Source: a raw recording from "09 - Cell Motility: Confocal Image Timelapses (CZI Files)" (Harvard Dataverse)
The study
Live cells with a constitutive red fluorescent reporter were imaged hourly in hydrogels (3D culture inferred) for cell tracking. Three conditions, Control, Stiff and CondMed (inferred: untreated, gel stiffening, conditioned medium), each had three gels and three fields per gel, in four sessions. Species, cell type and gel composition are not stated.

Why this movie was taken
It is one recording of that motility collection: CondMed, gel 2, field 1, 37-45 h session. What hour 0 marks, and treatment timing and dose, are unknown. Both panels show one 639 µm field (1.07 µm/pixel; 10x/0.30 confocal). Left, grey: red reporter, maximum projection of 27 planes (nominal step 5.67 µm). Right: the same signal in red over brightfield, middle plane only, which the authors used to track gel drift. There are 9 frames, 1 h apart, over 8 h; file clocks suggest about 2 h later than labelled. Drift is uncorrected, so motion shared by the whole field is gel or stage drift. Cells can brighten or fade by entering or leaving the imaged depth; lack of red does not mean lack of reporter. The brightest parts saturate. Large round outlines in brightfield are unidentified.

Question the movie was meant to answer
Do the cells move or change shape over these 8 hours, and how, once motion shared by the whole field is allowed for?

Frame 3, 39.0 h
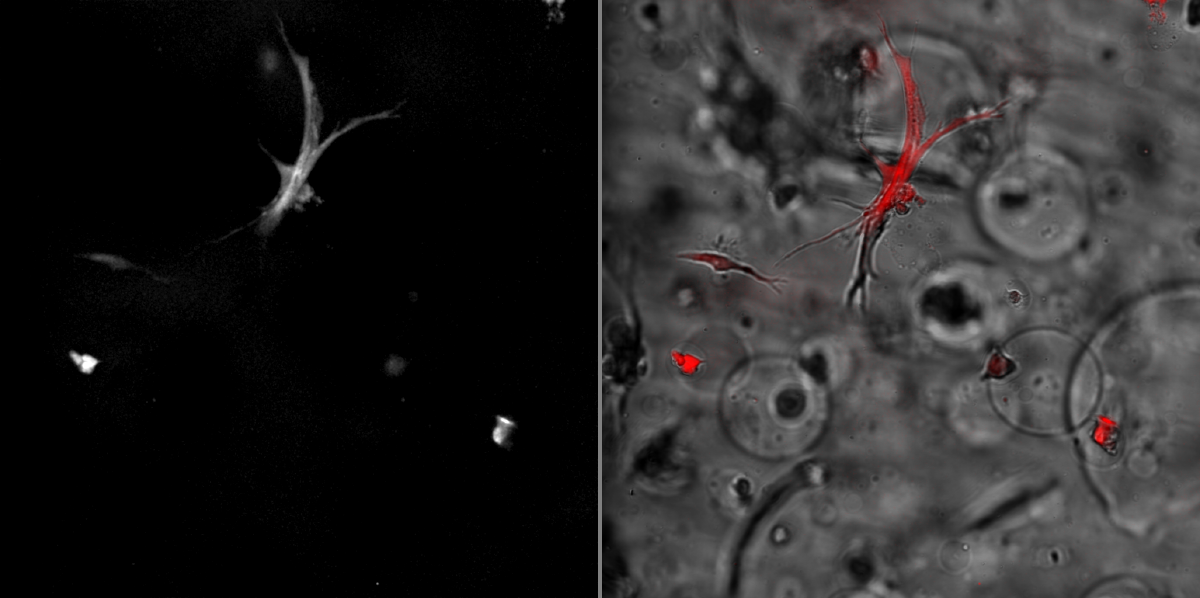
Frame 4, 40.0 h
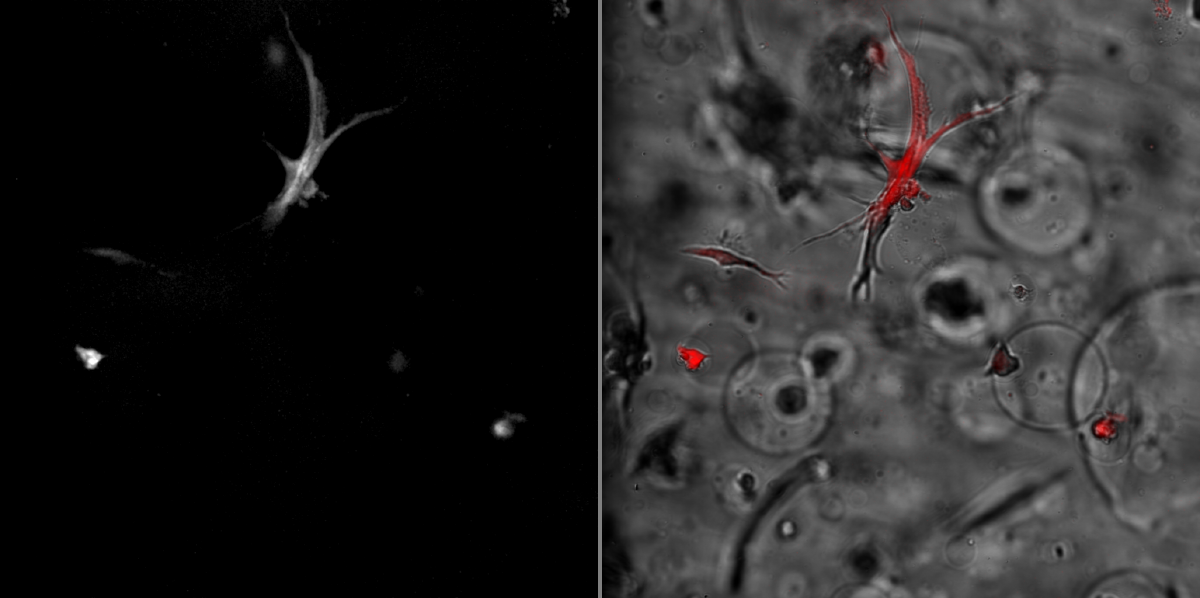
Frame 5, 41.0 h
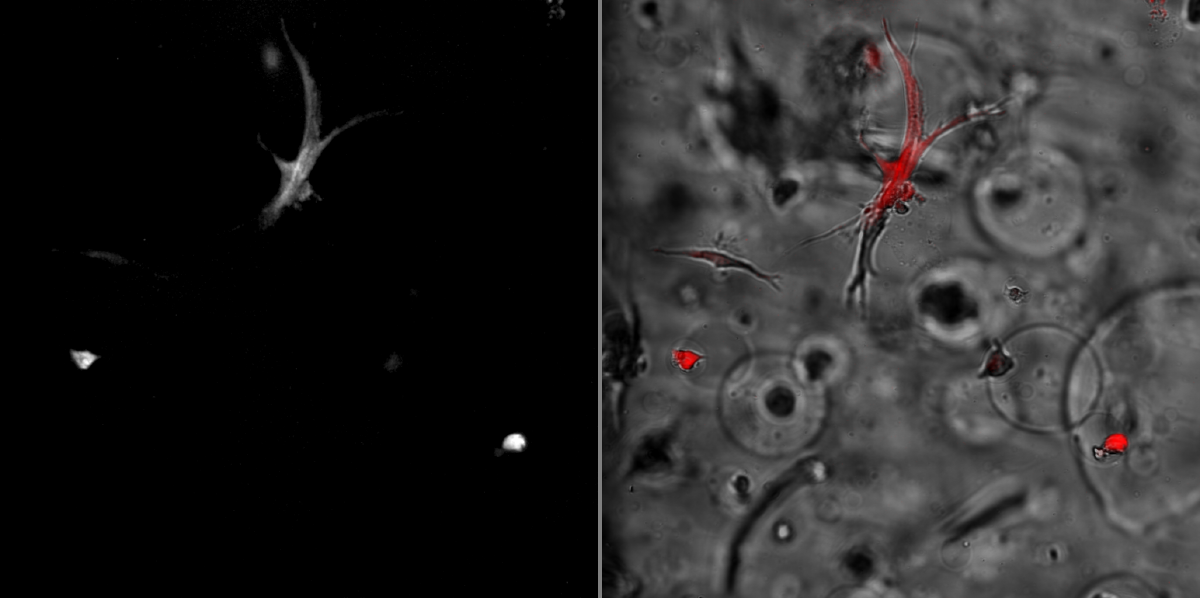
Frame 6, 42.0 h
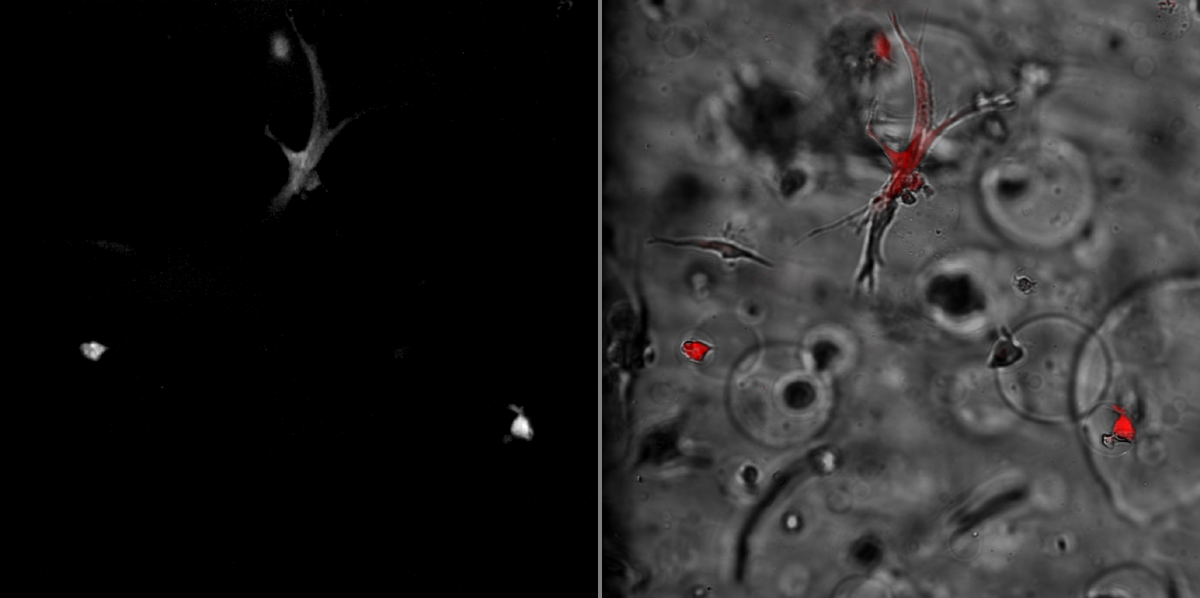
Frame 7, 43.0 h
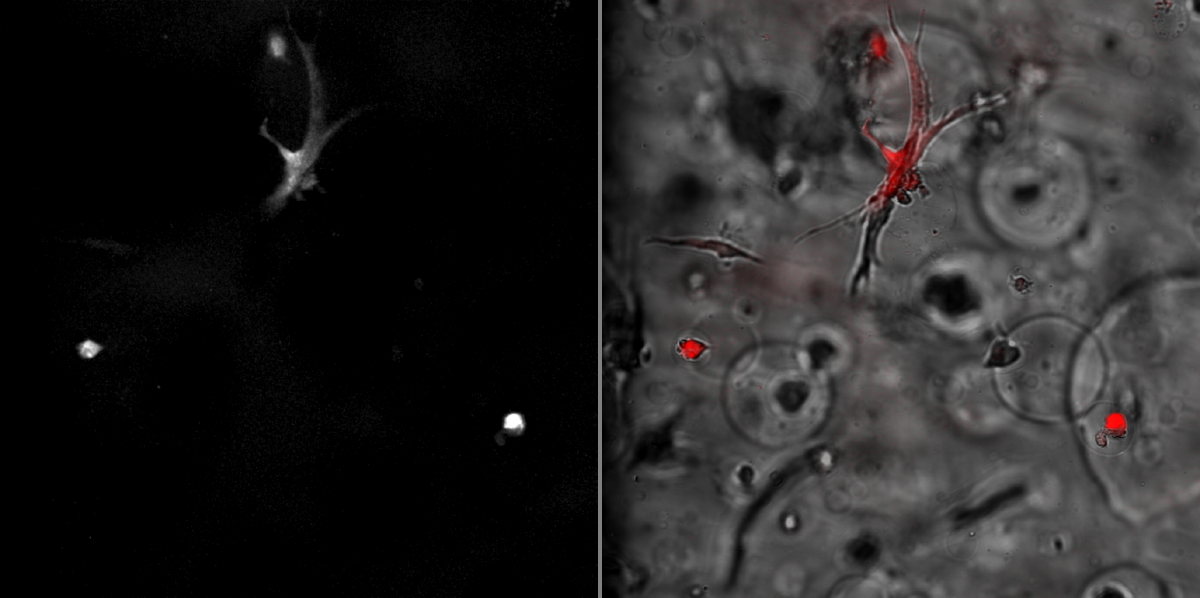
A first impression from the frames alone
Spread cells lose most detected reporter while staying sharp in the middle plane, which depth alone does not easily explain. Seen: by 41-43 h the spindle cell is almost absent from the reporter projection, yet its brightfield outline stays sharp and its ends keep remodelling. The branched cell's two long arms also fade while remaining visible. Inference: the projection covers 27 planes and brightfield is the middle plane, so a cell sharp in brightfield should lie well inside the stack. That weakens the summary's preference for a shifting imaged depth. Alternatives are real reporter loss (reduced expression, leakage, bleaching), changed light transmission above the cell, or an offset between brightfield and fluorescence focus. The diffuse haze falls and returns over a similar period, so part of the change may be a shared gain or offset.

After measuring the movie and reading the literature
Uneven cell fading is probably an imaging effect
In one gel field some cells lose about nine tenths of their detected red signal while their outlines stay visible, but other objects brighten and the brightfield image changes too, so uncorrected focus drift plus a session-wide signal dip is the likeliest cause, although the depth of each cell could not be tested.

What could not be tested comes first: only maximum projections were available, so no cell's depth was measured, and the decisive plane-by-plane test was not run.

The fading is real in these pictures. The spindle's red peak falls from 0.271 at 37 h to 0.012 at 42 h; the right arm of the branched cell does likewise. Part is shared: haze or background dips and returns in five of five other movies, and all 9 Control and 5 Stiff objects scored are dimmest at 42 h. At matched haze, 37 against 45 h, the spindle still keeps only about a tenth of its peak.

The fading is not special to spread cells. Of six distinct interior objects, four fall, including a compact cell that drops to 8%, one blob rises elevenfold, and one moves too much to score. Brightfield changes too: correlation with 37 h declines steadily to 0.44, against 0.82-0.91 in four of five other movies. The one other low movie, CondMed gel 1 field 2 (0.40), is also the one with strong selective changes. There, one arm of a cell is outlined but nearly dark at 37 h and bright at 45 h, while its lower leg reverses, still outlined; a second cell is outlined throughout and red only late. In those two cells, a visible outline did not predict detected red. This weakens the reader's argument that a cell sharp in brightfield must be well inside the imaged depth.

Several measurements go the other way. The spindle fades most, yet its brightfield is the best preserved of six places tracked (0.71). Within the two changing movies, local brightfield change does not predict red change (rho +0.48, n=11, p=0.14). Across six movies the association is not significant (p=0.11); pooling 26 clustered objects gives rho -0.47, p=0.016. The brightening blob did not narrow. Without the blob, only 5% of branched-cell pixels brighten, and its left tip also moves.

My reading, about 65%, is axial drift through a red-sensitive depth thinner than or offset from brightfield visibility, plus the shared dip. If 27 planes truly span about 150 µm around the brightfield plane, simple drift does not suffice; the reader was right about that, and listed a focus offset among alternatives. True loss in the lone spindle stays possible. Projection could create these changes: it hides depth, clips black and drops objects leaving the stack.

The record already cautions about focus drift. The nearest opened paper, PMC7318612, shows axial motion mimicking biological intensity changes in another system. Nothing biological is left as new.

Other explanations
Shared gain or black-level change alone, <5%: seen, but at f1/f9 the spindle is about 10% whereas Control objects end at about 0.85-1.7 times start (log2 -0.23 to +0.76, 9 objects). As a contributor it is near certain.
True reporter loss (expression, leakage, death), about 10% as main cause for the spindle: its brightfield is relatively preserved, which favours this; opposite changes elsewhere do not test this isolated cell. As the cause for the whole field it is unlikely, since the blob brightens and, in CondMed gel1 field2, parts of one cell reverse.
Photobleaching, <3%: same-session Control objects recover; dose per field is unknown.
Changed transmission or shadowing, about 10%: shadows in the haze and a moving out-of-focus mass are seen. Spindle-region brightfield mean falls only 67 to 54, but transmitted light does not measure excitation or collection loss exactly.
Movement, growth or redistribution by cells, about 8%: may explain the left tip, whose peak moves; does not easily explain several separate cells.
Depth-dependent loss or a failed or offset z-stack is part of the main reading and cannot be told apart within it.
Brightfield correlation may also fall through cell movement, illumination change or imperfect registration, so it is not a pure focus measure.

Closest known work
Nearest opened paper: PMC7318612 (passages). Same: z-motion changes ROI intensity and can mimic biology; a second channel is used as a position reference. Differs: two-photon, single plane, mouse synapses, shifts up to 8 um. Left as new: only this dataset-specific example and an unexplained mismatch with the nominal stack; no new biology.
Dataset record (opened): gives the same mechanism as a general caution, unmeasured.
PMC10022679 (passages): Fast4DReg corrects lateral and axial drift in 3D video and names thermal expansion and sample movement as causes. Differs: no brightfield/red mismatch.
PMC9980292 (word search returned no passages): 3D lung-matrix fibroblasts; link to this dataset not established.
PMC5943362 (abstract opening only): focus control; background.

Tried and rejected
Blob narrowing: no trend (FWHM 11-13 px), against the focus reading or uninformative. Within-movie link between local brightfield change and red change: wrong sign, n=11, p=0.14. Six-movie link: p=0.11. The first within-cell count (76%/14%) included the blob; corrected to 85%/5%. Left-tip brightening is no longer used as clean evidence because its peak moves. A whole-ROI red sharpness ratio was contaminated by neighbours and haze. Sums at f8-f9 are inflated by haze, so peaks were preferred. The lower-right object moves and was not scored. Registration failed in a check and was repeated in a check.

